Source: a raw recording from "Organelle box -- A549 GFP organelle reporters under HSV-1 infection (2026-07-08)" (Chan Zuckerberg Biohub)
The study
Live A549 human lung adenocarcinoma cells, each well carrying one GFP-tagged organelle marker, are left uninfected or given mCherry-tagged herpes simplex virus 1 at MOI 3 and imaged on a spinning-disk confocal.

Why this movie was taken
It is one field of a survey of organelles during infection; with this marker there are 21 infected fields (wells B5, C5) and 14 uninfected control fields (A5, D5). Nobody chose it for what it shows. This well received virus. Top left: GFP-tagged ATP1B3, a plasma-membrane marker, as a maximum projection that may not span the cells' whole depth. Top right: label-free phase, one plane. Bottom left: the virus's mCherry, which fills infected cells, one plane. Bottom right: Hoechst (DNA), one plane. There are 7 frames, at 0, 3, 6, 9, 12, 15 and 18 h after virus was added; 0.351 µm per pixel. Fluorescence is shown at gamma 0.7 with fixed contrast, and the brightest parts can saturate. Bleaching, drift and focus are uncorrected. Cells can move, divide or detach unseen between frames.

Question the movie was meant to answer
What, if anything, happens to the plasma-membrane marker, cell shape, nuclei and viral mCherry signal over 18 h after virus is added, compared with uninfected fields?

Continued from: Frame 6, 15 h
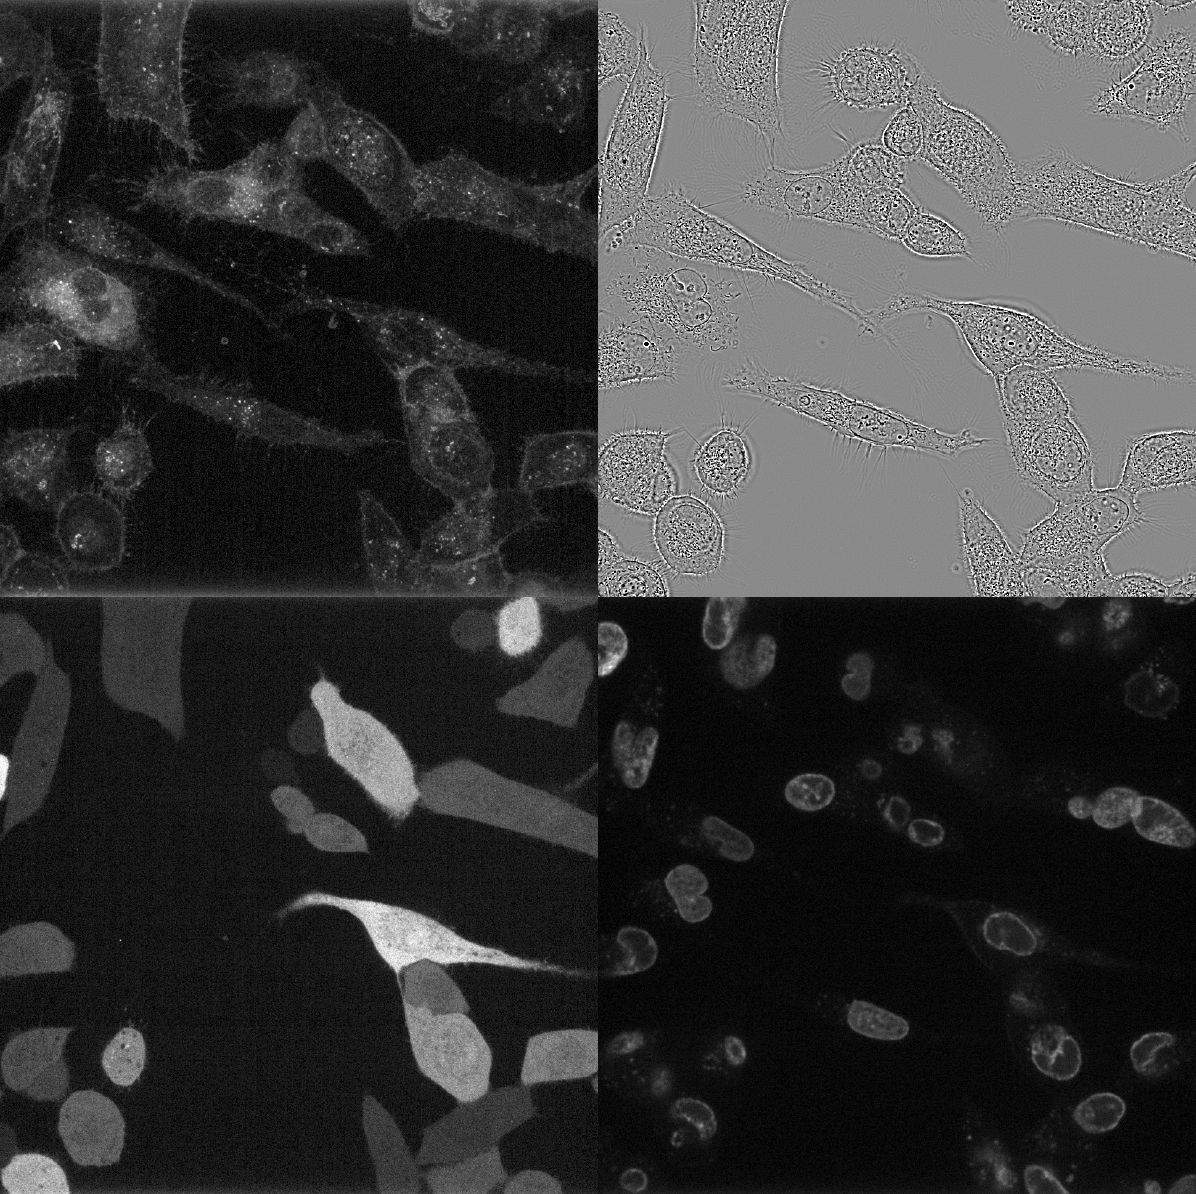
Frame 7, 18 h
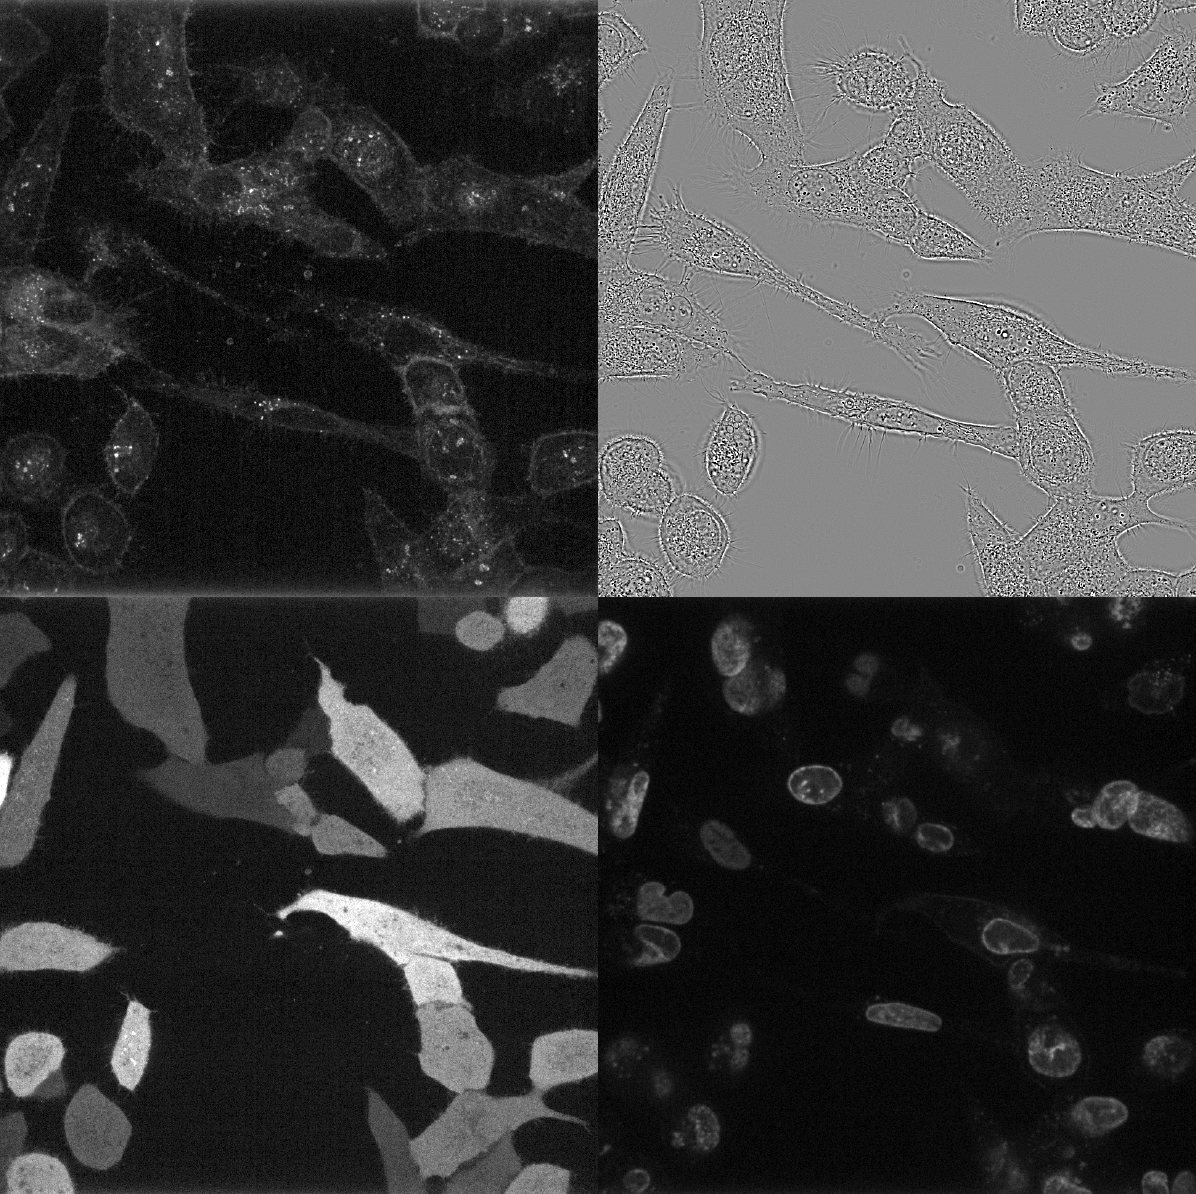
Late-starting infections are now catching up, while viral protein levels off in some earlier cells. The wedged cell has brightened about threefold, overtaking the oval cell, which changed little, as did the binucleate cell. The spread upper-cluster cell becomes faintly mCherry-positive for the first time; its DNA already had a peripheral rim at 15 h, so chromatin remodelling again preceded visible reporter.

Shape does not follow one path: the small round lower-left cell has lengthened, its mCherry has about doubled, its larger holes have gone and its bright specks remain, perhaps aggregates or cargo-filled compartments. One mCherry-negative spindle has stretched until it meets the oval cell, its nucleus elongating with it; undetected infection or ordinary migration could explain this.

The bilobed-nucleus cell, the brightest for ATP1B3 from 9 to 15 h, has lost about two thirds of its signal since 15 h but remains mCherry-negative. Field-wide, ATP1B3 per cell area is now about 70% below 0 h, against 10–30% in uninfected fields, so bleaching explains little of it; undetected infection or loss of cell thickness remains possible in this cell. The wedged cell's ATP1B3 outline is clear again, so its fading at 15 h was not lasting loss. Most positive cells remain attached, without obvious widespread lysis. Uninfected fields close into near-continuous sheets by this time, so separation and marker loss go with virus addition.

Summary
HSV-1 delivers its genome to the nucleus, replicates there and redirects host synthesis, so mCherry reports accumulated viral protein, not entry. At 0 and 3 h these A549 cells made no detectable mCherry and behaved like motile epithelium. ATP1B3, the Na⁺/K⁺-ATPase β3 subunit, marked contacts, ruffles and perinuclear pools, and probably three cells divided by 6 h; no clear mitotic figure appears later, though cells still divide late in uninfected fields. By 6 h two cells were mCherry-positive, one with a chromatin rim around a dim interior, and several others had retracted. By 9 h a small cohort had brightened strongly, including cells that were already compact at 6 h. Positive cells made up about 13% of the cell-covered area at 9 h, 42% at 12 h, 70% at 15 h and 84% at 18 h, when late starters were catching up and some early cells had levelled off. Many nuclei had exchanged textured chromatin for rims or crescents, probably displaced by replication compartments. Most positive cells stayed attached, some rounded and others elongated.

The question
Viral mCherry is clear: absent at 0 and 3 h, faint at 6 h, strong in a subset at 9 h and present in most cells at 15–18 h; three uninfected fields stay dark. Many nuclei change from textured to hollow, rimmed chromatin, which is rare in those controls, and nuclear profiles shrink to about 12 h before some swell. Broad, contacting cells separate mainly between 3 and 12 h: cell cover rises from 72% to 78% by 3 h, then falls to about 50%, whereas uninfected fields rise from 65–77% to 92–100%. ATP1B3 per cell area falls by about 70%, against 10–30% in uninfected fields, and puncta stand out as the diffuse signal fades, although outlines persist. Bleaching alone therefore cannot explain the loss. mCherry-negative cells also dim, perhaps from infection below detection. An infected field in another well shows the same retraction and a 66% fall in ATP1B3, so the changes go with virus addition. The mechanism is unresolved: host shutoff, internalisation and shape change are all possible. In other cells, HSV-1 lowers many host proteins late in infection and selectively remodels the cell surface (PMC7539533).

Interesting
1. Chromatin remodelling can precede visible reporter: the spread upper-cluster cell had a rim at 15 h but faint mCherry only at 18 h. Replication may start before enough reporter matures to be seen. Fairly confident of the order in this cell, less of the cause. Test with an ICP8 reporter or labelled viral DNA, with and without a polymerase inhibitor.

2. Infection is strikingly asynchronous. Of the two cells richest in ATP1B3, the crescent-nucleus one, brightest at 0–3 h, was mCherry-positive from 12 h, while the bilobed-nucleus one, brightest from 9 to 15 h, was still negative at 18 h, so high ATP1B3 does not predict escape. Two probable sisters came on together. Chance in virus dose, cell state or second-round spread could explain the timing; onset varied by more than 3 h even at MOI 5 elsewhere (PMC5671993). Confident of the timing, not the cause. Test by tracking many cells with neutralising antibody added after entry, and by varying MOI.

3. Marker loss and retraction run ahead of visible reporter: by 9 h ATP1B3 had fallen about 45% field-wide, alike in positive and negative cells. Sub-threshold infection is the likeliest cause, but a response to neighbours' signals is possible. In one cell ATP1B3 also formed coarse perinuclear rings at 12 h, then puncta at 15 h. Confident of the fall, moderately of the rings, given a projection. Test with surface-only ATP1B3 labelling, Golgi and endosome markers, and an immediate-early reporter.

